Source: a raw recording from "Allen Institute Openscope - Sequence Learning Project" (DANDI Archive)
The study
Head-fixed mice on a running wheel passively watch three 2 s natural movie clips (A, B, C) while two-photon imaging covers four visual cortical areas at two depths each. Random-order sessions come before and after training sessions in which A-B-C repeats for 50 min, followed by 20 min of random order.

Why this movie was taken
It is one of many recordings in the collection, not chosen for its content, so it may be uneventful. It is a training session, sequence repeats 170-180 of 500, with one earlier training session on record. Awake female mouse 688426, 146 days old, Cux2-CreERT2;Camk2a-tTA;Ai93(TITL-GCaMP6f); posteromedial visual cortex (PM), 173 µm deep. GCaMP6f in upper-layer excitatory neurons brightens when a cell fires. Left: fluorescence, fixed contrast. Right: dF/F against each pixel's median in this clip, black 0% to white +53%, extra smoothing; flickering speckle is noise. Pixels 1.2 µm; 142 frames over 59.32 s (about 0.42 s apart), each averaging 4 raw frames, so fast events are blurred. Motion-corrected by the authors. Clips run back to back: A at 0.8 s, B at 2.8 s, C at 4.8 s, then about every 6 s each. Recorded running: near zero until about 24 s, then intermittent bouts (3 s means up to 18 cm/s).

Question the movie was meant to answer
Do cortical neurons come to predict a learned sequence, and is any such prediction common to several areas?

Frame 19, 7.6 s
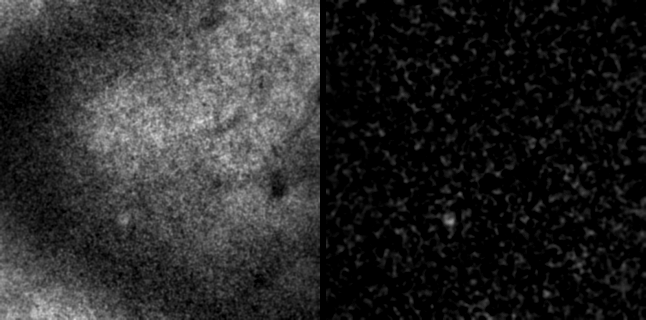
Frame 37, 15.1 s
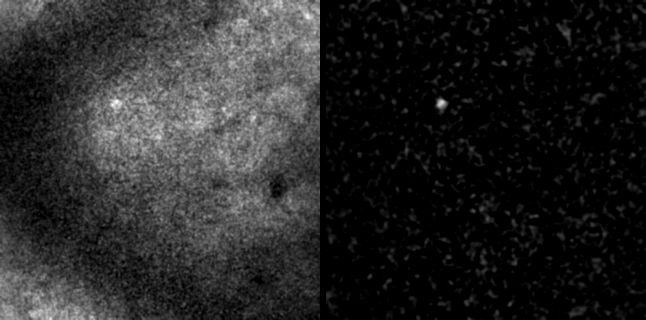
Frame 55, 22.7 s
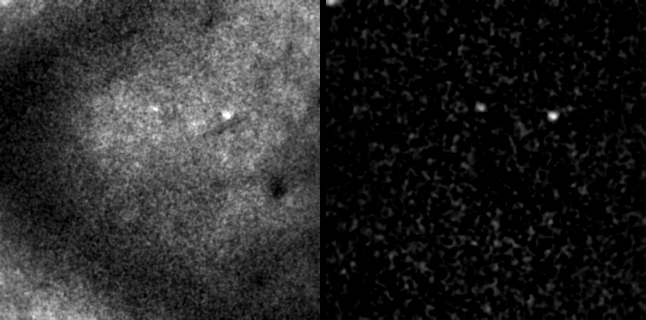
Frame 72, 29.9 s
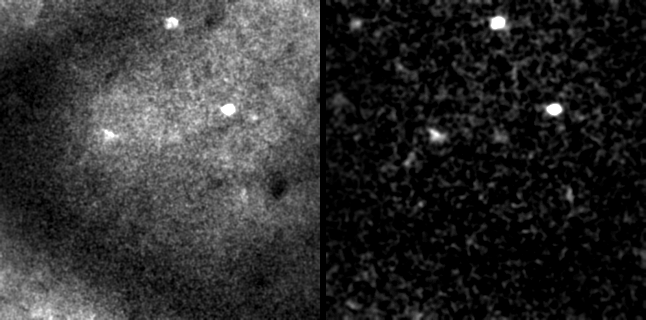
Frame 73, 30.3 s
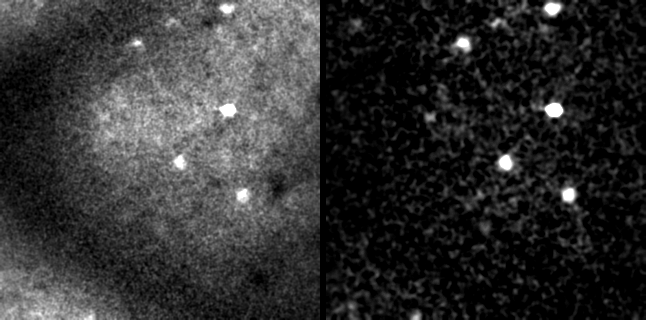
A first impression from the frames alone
The A-opening neuron fires only on passes where the shadow-side late-C neuron is active close to the switch. Frames and notes show that the A-opening cell fired at 1.3, 7.2, 31.1, 43.3 and 49.2 s. On those passes the shadow-side late-C cell was lit within about 0.1 s of the C-to-A switch (about 0.8, 6.7, 31.1, 42.9 and 48.8 s). The A-opening cell was not reported on the passes near 13, 19, 25, 37 and 55 s. On those the late-C cell was either unreported or already faint or gone 0.2-0.3 s into A (37.0, 55.1 s). The match holds on all ten passes, although the notes treated the failures as simple unreliability. Inference: the A-opening response may depend on the activity that precedes it, through a shared gain state, a chain of activity, or tuning to the C-to-A transition rather than to A alone. I picked this pair after seeing the data. Both cells lie on the same side of the field, so tilt or axial motion could make them appear and vanish together.

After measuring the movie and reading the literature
Two neurons share some strong and silent passes
A mouse neuron that answers the start of clip A was clearly active on 5 of the 7 passes on which a neuron active at the end of clip C was also active and on 0 of the other 3, a link too weak to prove in ten passes and not repeated in another recording of the same cells.

What could not be tested comes first. The needed tests are the pair's correlation over all 500 repeats, with pupil and axial position removed, and P's response to A after C against A after other clips following training. Neither can be run on one-minute excerpts. The nearest available test, random order before training, offers one C-to-A switch with T active, and P did not respond.

Two upper-layer PM neurons fire at neighbouring moments of the A-B-C cycle: T at the end of C, P about 0.3-0.5 s into A. Both give real somatic calcium events. P fired clearly on 5 of 7 passes with T active and on 0 of 3 without (Fisher p 0.083). The reported ten-of-ten match, based on T being lit close to the switch, fails. On passes 7 and 10 T was bright in the very frame spanning the switch; frame start times had been read as instants. P also responded weakly on pass 10 and marginally on pass 7.

The graded correlation (r 0.70, rho 0.79) was picked post hoc. It is not significant within T-active passes, nor once passes 6 and 9 are dropped (r 0.31; rho 0.60, p 0.12). Five of 34 comparable cells match P at least as well by r, and one by rho.

My reading is that two separately tuned, unreliable cells look linked mainly because passes 6 and 9 were strong for many C-period cells. That gain tracks T and P and reduces their linear partial correlation to 0.30 (p 0.44). Evidence against it is substantial: by ranks the link survives (0.76, p 0.018); A- and B-preferring cells share none of the gain; and without passes 6 and 9 no population excess remains. Both passes fall in running bouts, but passes 1-2 had responses without running, and PM is reported to decrease on average with running (PMC8967903). Cause is therefore untested, and I put this reading at about 55%.

The same cells were located in two other recordings. In random order T fired late in C before grey on 4 of 4 switches, so it does not announce A; P leaned towards A mostly after clips other than C (p 0.012). In the earlier training session the T-P correlation was weak (rho 0.39, p 0.26).

Averaging four frames created the timing split but cannot erase a P response: frame phase lowers a peak to 56-68% at worst. Clipping compresses T's largest peaks. Lateral motion is small; running-linked axial motion is not excluded, since the structural match was lowest on passes 6 and 9.

Gain-variable, time-locked movie responses are known in V1 (PMC8397750). Nothing new is established here. The claim covers one pair in one mouse.

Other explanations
1. Coincidence and selection. One pair was chosen after viewing from 351 measurable pairs; 11.7% reach r 0.70 and 2.0% reach rho 0.79. Fisher p is 0.083 even before selection. About 20%.

2. Chain or drive from T or its ensemble to P. For: T precedes P by about 0.4 s; 0 of 3 passes without T had clear P; the rank partial survives C-period gain (p 0.018). Against: 2 of 7 T-active passes had little P; one random-order switch with T at 20% had no P; in rec_16015390 P reached 11% with T at 4%. About 10%.

3. P tuned to the C-to-A transition or the learned order. For: every clear P event in fixed order follows C, but there A always does. Against: in random order P leans to A after A or B (9, 4, 6, 4, 2%) and not after C (4, 3%) before training. It does not itself explain variation among C-to-A passes. About 7%.

4. Axial motion or tilt. Against: small lateral shifts, local structure unrelated to P, T and P peak in different frames. Against this dismissal: brightness near P and T correlates weakly with them (0.22, 0.29), whole-field structure correlates -0.49 with T, and the match is lowest on passes 6 and 9 (0.715, 0.704; mean 0.748). Bright somata alone would lower the match, but running-linked z motion is not excluded. About 8%.

5. Neuropil bleed-through: cells are about 105 px apart with local ring subtraction; negligible.

6. Averaging: it produced the "close to the switch" split (frame start times read as instants). It cannot produce the missing P responses: simulated frame phase lowers a binned peak to no less than 56-68% of its maximum, whereas P ranges from 68% to 2%.

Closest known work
Nearest: PMC8397750 (opened, passages read). Mouse V1 layer 2/3 answers repeated movie clips with brief episodes of stable timing and variable gain, with high trial-to-trial variability. Same: fixed-time events of varying size, shared across neurons. Differs: V1, GCaMP6s, mainly weeks, no pair contingency across a clip switch.

PMC4534383 (opened, passages read): V1 variability is largely shared through a multiplicative gain and an additive offset. Differs: V1, spikes, no learned sequence.

PMC8967903 (opened, passages read): running tuning is diverse, and PM activity on average often falls with running during stimuli. This is opposite in sign to passes 6 and 9 here, so it does not support a simple running gain in PM.

PMC10849505 (search opening only): multi-day sequence learning in V1 layer 2/3 with activity at omitted stimuli.

Left as new: nothing established; only an untested T-P contingency in PM.

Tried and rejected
T timing (centroid rho -0.36; T at the switch rho 0.43; both n.s. in T-active passes). Running as the whole cause: passes 1-2 fire without it. A single field-wide gain: rejected by the A/B-cell control and by dropping passes 6 and 9; this corrects my first draft, which also wrongly ranked T first by rho (it is second). Lateral drift and duplicate frames: rejected. A registration script failed on an argument and was rerun. Literature searches for a transition-gated pair found no equivalent.

